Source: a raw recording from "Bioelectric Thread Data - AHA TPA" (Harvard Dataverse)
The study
Fibrin threads are seeded with human iPSC-derived cardiomyocytes (WTC-GCaMP6f) and 5% cardiac fibroblasts, meant to carry excitation between pieces of heart tissue. The collection compares fabrication and culture conditions; this thread was in RPMI/B27 (inferred from file names).

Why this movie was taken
It is one of repeated, non-independent trials on one thread, unpaced or paced at different rates. Here the trigger logged 13 pulses, the first at 0.29 s, then every 0.625 s (1.6 Hz), site logged as "top right"; a stimulus does not imply a response. Four panels show one field. Top: voltage-dye camera (di-4-ANEPPS), raw left, -dF/F (0-2%) right, dominated by motion and vibration and not a reliable voltage readout. Bottom: GCaMP6f, raw left, dF/F (0-15%) right, bright = higher calcium. Channel identities are inferred. 60 µm per camera pixel, enlarged 2x; 409 frames of 20 ms, each averaged from 1 ms frames, 0-8.18 s. Change is against a running baseline (2 s top, 4 s bottom), lightly smoothed and damped in dim areas. Motion is uncorrected, so edge flicker may be movement and glow beside tissue scattered light. Use of a contraction blocker is not recorded.

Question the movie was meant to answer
Does calcium in the thread change during pacing, where, and with what timing relative to the pulses?

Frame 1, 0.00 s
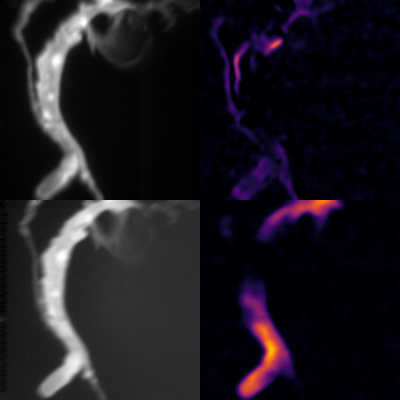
The tissue is a millimetre-scale fibrin thread that carries human iPSC-derived cardiomyocytes and a few cardiac fibroblasts; it arches from its upper end, called the upper attachment here, where it leaves the view and thin membranous material hangs, to a thick stump and a finer strand at the lower end. A thin side strand runs beside it. In cardiomyocytes generally, an action potential opens L-type calcium channels, calcium entry triggers further release from the sarcoplasmic reticulum, and SERCA and the sodium-calcium exchanger then clear it. Gap junctions pass the depolarization to neighbours, so a well-coupled thread should carry a calcium transient along its length. GCaMP6f reports that transient, lagging the electrical event. The experiment asks whether pulses every 0.625 s, logged at the upper right, drive such transients, and where.

The thread is already active 0.29 s before the first logged pulse: GCaMP6f is raised in the upper arm and, more strongly, in the lower bend and stump, while the middle stays near baseline. This calcium therefore cannot be a response to a logged pulse; it comes from an earlier beat or beats, either spontaneous or driven by stimuli that are not in the log. The quiet middle could mean two separately active regions, poor coupling, or one wave caught at different phases. A small patch on the side strand is faintly raised too. A single frame cannot show whether calcium is rising or falling.

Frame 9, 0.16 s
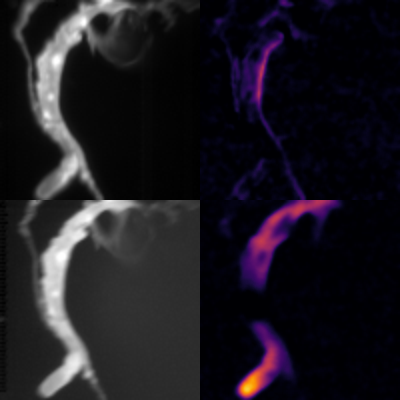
Calcium activation is travelling down the thread from the upper attachment toward the stump. The leading edge of raised GCaMP6f moves from the upper arm into the mid-thread, while calcium at the attachment starts to fall. Ahead of it, an earlier transient is finishing: the stretch above the bend returns to baseline, then the bend dims, while the stump brightens. The quiet gap moves down between them, so the quiet middle noted earlier was probably cells recovering between two beats rather than poorly coupled tissue.

The front covers about 1.5 mm in 0.16 s, roughly 0.9 cm/s at 60 µm per camera pixel (about twice that if the view shown is the full logged 12 mm field). Either speed is far too fast for calcium diffusion or a typical cell-to-cell calcium wave, so each cell is probably releasing calcium after an action potential passed through gap junctions. It is slow even beside strands of pure mouse stem-cell-derived cardiomyocytes, about 5.5 cm/s against 35 cm/s for primary ventricular cells [PMC4585316]. Both waves precede the first logged pulse. In two unpaced recordings of this thread, one spontaneous beat in 8 s began in the lower mid-thread and spread both ways, so waves entering from the attachment more probably reflect unlogged earlier pacing than a spontaneous focus there. The shifting edge signal in the voltage panel probably reflects thread movement.

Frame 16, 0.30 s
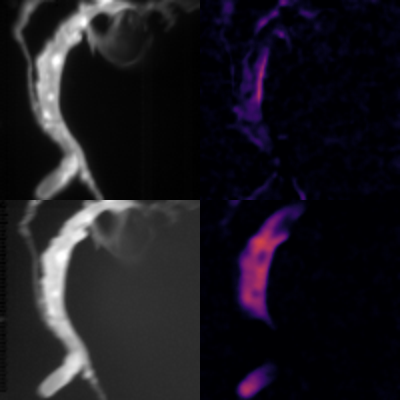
The same beat keeps moving down the thread, with activation at its front and recovery behind it. Raised GCaMP6f advances about 1 mm through the mid-thread toward the bend, at roughly 0.7-0.8 cm/s, perhaps slightly more slowly as the thread narrows, while calcium near the attachment falls almost to baseline. The earlier beat is ending: the bend has cleared and the stump, last to activate, is now dimming, probably as SERCA and sodium-calcium exchange remove calcium. This order supports conduction of successive beats rather than two independent regions. The side-strand patch is fading slowly in place instead of passing on a front, so it does not seem to belong to these beats.

Two small mid-thread spots change less than the tissue around them and match spots that are bright in the raw image; they are probably dead or dense clumps whose constant fluorescence dilutes the fractional change.

The first logged pulse has only just occurred. No new rise appears at the attachment, but about 10 ms is too short for GCaMP6f to show a response.

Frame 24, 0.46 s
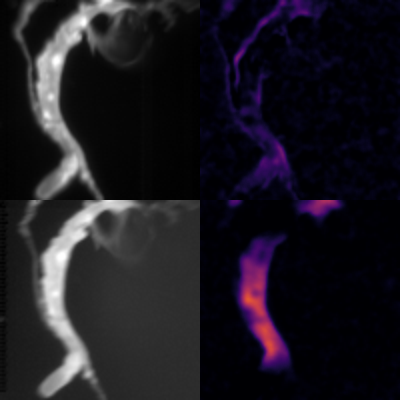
A new beat is starting at the upper attachment while the previous one is still crossing the lower thread. GCaMP6f begins to rise at the attachment about 0.09-0.11 s after the first logged pulse, then strengthens and spreads locally. That delay would fit capture near the stimulation site plus conduction and indicator lag, but the earlier beat also arrived from this end before any logged pulse. One coincidence cannot separate capture from a spontaneous focus or unlogged pacing. If the pulses drive it, the next rise should come near 1.0 s.

The older wave passes through the narrowing thread and bend to the base of the stump, nearly 2 mm at roughly 1 cm/s, so any slowing on the way to the narrow stretch was not sustained. The stump returned to baseline before this front arrived, so its cells have probably recovered enough to fire again. Behind the front, calcium falls in the upper arm, leaving a quiet stretch between the two beats.

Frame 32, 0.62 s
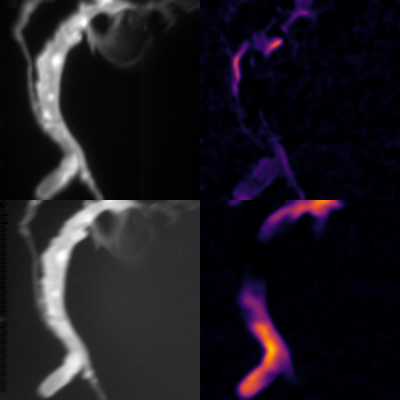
The older beat completes its passage and fills the stump, while the new one travels down the upper arm. GCaMP6f rises from the stump's base to its tip by about 0.56-0.60 s, so conduction did not fail at the bend, where calcium now peaks. The new front has advanced about 2 mm from the attachment, again near 1 cm/s. The older beat's trailing edge descends at a similar speed as calcium is cleared from the mid-thread, so the transient probably lasts about as long in each segment. The gap between beats is therefore recovering tissue, which the new front has yet to enter.

The activation pattern now resembles that at 0.00 s: upper arm, bend and stump raised, middle quiet. This suggests beats roughly 0.6 s apart, close to the pacing interval. That makes unlogged pacing before the first pulse plausible; a spontaneous focus at a similar rate would look the same, but unpaced recordings of this thread show no such rapid rhythm. The growing edge signal in the voltage panel fits tissue motion, probably contraction.

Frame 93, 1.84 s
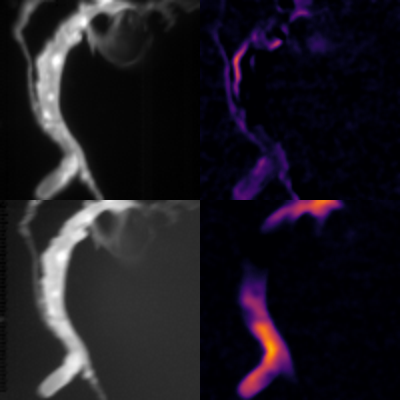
The thread keeps conducting beats one for one with the pacing interval, with no visible drift or failure. At 1.22 and 1.84 s, almost exactly one interval apart, GCaMP6f shows the same pattern as at 0.62 s, allowing for a slightly earlier phase: attachment, bend and stump raised, upper-middle thread recovered. The next rise at the attachment appears at 1.62-1.64 s, 0.08-0.10 s after the pulse due at 1.54 s, matching the delay after the first. This repeated timing favours capture. A spontaneous focus at nearly the same rate remains possible but would be new for this thread, which beat once in 8 s when unpaced; the similar spacing before the first pulse still suggests earlier unlogged pacing.

Each beat takes roughly 0.8 s to reach the stump, longer than the pacing interval, so two waves share the thread for part of each cycle. Calcium stays raised locally for about 0.5 s, leaving little more than 0.1 s of rest, yet the tissue fires again. These cycles show no obvious alternation in strength, so calcium release and clearance are probably keeping pace.

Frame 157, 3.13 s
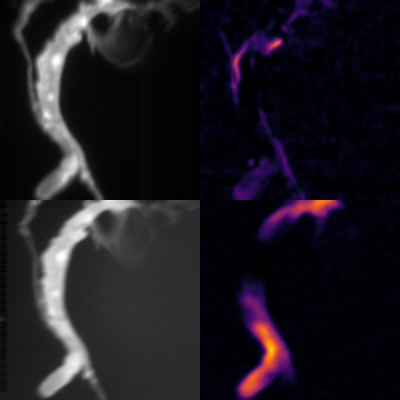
The thread is still in steady one-for-one conduction, with no visible change in route or strength after two more pacing intervals. The states at 2.51 and 3.13 s, one interval apart, are nearly identical, and both differ from 1.84 s only by a slightly later phase. GCaMP6f returns at the attachment faintly at 2.87-2.89 s and clearly by 2.97 s, so the rise begins 0.08-0.10 s after the pulse due at 2.79 s. Holding this phase over several pulses strengthens the case for capture, although the activity before the first pulse still prevents proof.

The stump falls almost to baseline by 2.89 s, and the next wave enters its base by about 3.0 s, so recovery there is short but sufficient. Dim mid-thread spots recur in the same places as the wave passes, which supports fixed, weakly responding clumps. The bend and stump repeatedly show a larger fractional rise than the middle. This could reflect denser active cardiomyocytes or less constant background fluorescence, not necessarily stronger calcium release.

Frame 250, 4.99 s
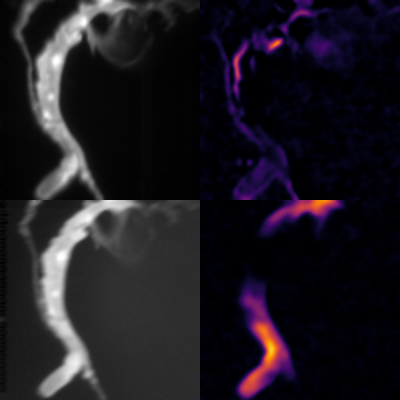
The thread remains locked to the pacing interval after three more cycles, with no visible change in route, speed or strength. GCaMP6f at 4.99 s nearly reproduces the pattern at 3.13 s, with the upper front slightly less advanced, as expected for a sample about 10 ms earlier in the cycle. Calcium at the attachment is barely detectable at 4.75 s and clear by 4.77 s, 0.08-0.10 s after the pulse due at 4.67 s. The steady delay again favours capture over a spontaneous focus at nearly the same rate.

Each wave of raised calcium spans about 4-4.5 mm, as expected from roughly 0.9 cm/s and a 0.5 s transient. Only 1-2 mm of recovered tissue separates it from the next, so much slower clearance would make successive transients overlap. At 0.5 Hz pacing the same thread's transients last about 1.1 s, so the cells must shorten them to follow this rate. No missed or alternating beats appear in the sampled cycle. The running baseline could, however, hide a slow rise in resting calcium, so apparent full recovery means only return to that reference.

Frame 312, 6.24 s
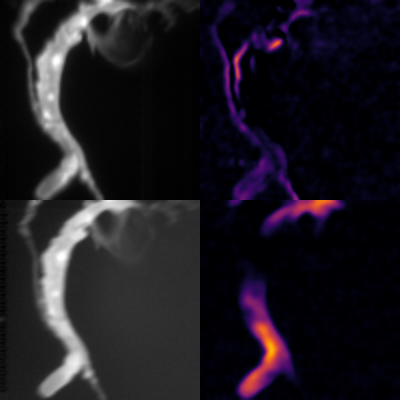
The thread is still conducting one calcium wave per pacing interval, with no visible failure, alternation or fatigue. GCaMP6f at 6.24 s almost repeats the pattern two intervals earlier, apart from a shift of about one frame or less. Calcium reappears at the attachment at 5.99-6.01 s, 0.07-0.09 s after the pulse due at 5.92 s, so a free-running focus would have to match the pacing rate to well within 1% over nine intervals. Capture is now the better explanation, though the beats before the first pulse remain unexplained.

The side strand does something different. From about 5.33 s, calcium rises in a small patch on its upper part, creeps up the strand at 1-2 mm/s, and fades over roughly a second while the main thread fires twice. This event is too slow and too rare to follow the pulses, so it is probably a spontaneous, local calcium wave in cells poorly coupled to the thread; the patch fading at the start of the recording was probably an earlier one.

The main thread also appears to move once per beat: edge signal in the voltage panel shifts from its outer to its inner border and back as calcium passes. This is probably contraction, which would mean it is not fully blocked.

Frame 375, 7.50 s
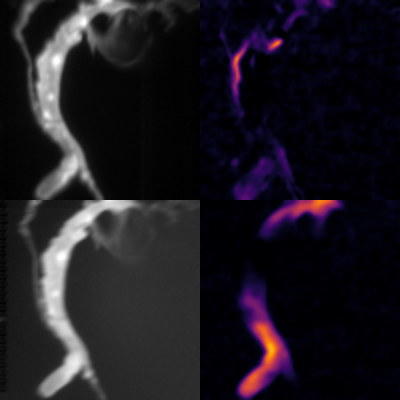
The thread is still conducting one calcium wave per pacing interval near the end of the recording, with no visible failure or fatigue. GCaMP6f at 7.50 s matches 6.24 s, two intervals earlier, apart from a slightly more advanced upper front. It also matches 6.88 s, one interval earlier, so consecutive beats show no obvious alternation. Calcium at the attachment is only just detectable at 7.26 s and clear by 7.28 s, about 0.10 s after the pulse due at 7.16 s, so locking has held for eleven intervals. The side strand is quiet again through these beats, which supports its slow event being separate from the paced rhythm.

The beats before the first logged pulse fit this same rhythm, with no obvious phase jump when logging began. If the pulses capture the thread, pacing had therefore probably already started; otherwise a focus happened to share both rate and phase.

In the voltage panel, the mid-thread border signal recurs with each beat, consistent with contraction. The weaker signal along the side strand and lower thread also recurs at the beat rate but varies from beat to beat, so it probably mixes movement pulled by the thread with vibration.

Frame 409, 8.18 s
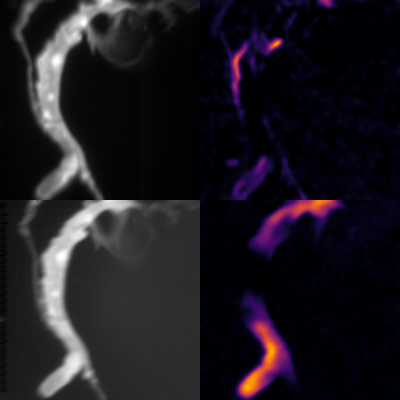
The thread ends the recording still carrying one calcium wave per pacing interval. The thirteenth and last logged pulse, due at 7.79 s, is followed by a new rise: GCaMP6f is absent from the attachment at 7.86 s and present by 7.90 s, a delay of about 0.1 s, so locking spans twelve intervals. Compared with 7.50 s, the upper front has advanced about half a millimetre, as expected from a sample 0.055 s later in the cycle at roughly 0.9 cm/s.

The stump, cleared by 7.96 s, is filled again at 8.18 s. That calcium belongs to the wave that left the attachment after the twelfth pulse, while the latest wave is still in the upper arm. The stump therefore runs a beat behind, and its timing against the nearest pulse would mislead.

Capture remains the best explanation, but the movie ends before the next interval would show whether beating continues unpaced.

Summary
Cardiomyocytes along the fibrin thread act as a slow excitable cable. Each beat enters at the upper attachment, travels through the arm, mid-thread and bend, and ends in the stump. The front moves at roughly 0.9 cm/s at 60 µm per camera pixel (about twice that, with all lengths doubled, if the view is the full logged 12 mm field), far too fast for calcium diffusion. Each cell is therefore probably activated by a conducted action potential, followed by sarcoplasmic reticulum release and clearance by SERCA and sodium-calcium exchange.

The thread was already conducting at 0.00 s, before the first logged pulse at 0.29 s. A new GCaMP6f rise appeared at the attachment at about 0.38-0.40 s. That beat crossed the thread in about 0.8 s, longer than the 0.625 s interval, so two waves shared the thread for part of each cycle (0.00, 1.84, 6.24 s). Local calcium stayed raised for about 0.5 s, then returned to the running baseline, which could hide raised resting calcium. Beats stayed evenly spaced to 8.18 s, none dropped, with no obvious alternation. The side strand instead showed a rare, slow calcium event of its own (about 5.3-6.3 s).

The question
Calcium clearly changes during pacing: GCaMP6f rises once per interval along the whole main thread, attachment first and stump last (0.46, 1.84, 6.24, 8.18 s; kymograph). The side strand does not follow the pulses, and conduction in the fine lower strand is not established. The attachment rises 0.07-0.11 s after each pulse examined. The stump rises about 0.8 s after the attachment, so it runs a beat behind.

Capture is the best explanation, though this movie alone cannot prove it because beats precede the first logged pulse. Other recordings of this thread support it: unpaced, it beat once in 8 s from the lower mid-thread, spreading both ways; at 0.5 Hz it was quiet before the first pulse, then each pulse launched one wave from the attachment.

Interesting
1. Only 1-2 mm of recovered tissue separates successive waves of 4-4.5 mm. At 0.5 Hz the same thread conducts in about 0.5 s rather than 0.75 s, with transients of about 1.1 s rather than 0.5 s and larger fractional rises. Such rate-dependent slowing and shortening is known in iPSC cardiomyocyte layers [PMC9830584]. Incomplete sodium-channel recovery, sparse gap junctions or fibroblast loading are guesses. Faster pacing would reveal when block or alternans begins; connexin-43 staining or sodium-channel block would test the cause.

2. The beat before the first logged pulse matches the later rhythm in phase, and the second 1.6 Hz trial starts in the same phase. Pacing had therefore very probably begun before the log. The full trigger log, or stopping or shifting the pacing, would settle it.

3. Calcium signals are uneven. Bend and stump show larger fractional rises than mid-thread, at 0.5 Hz too, and fixed spots respond weakly; cell density, dead clumps or background fluorescence could explain this. The side-strand event creeps at 1-2 mm/s, unrelated to the pulses, and recurs in the second trial, which suggests poorly coupled, spontaneously active cells. Troponin and viability staining, and dye coupling across the strand, would test these.

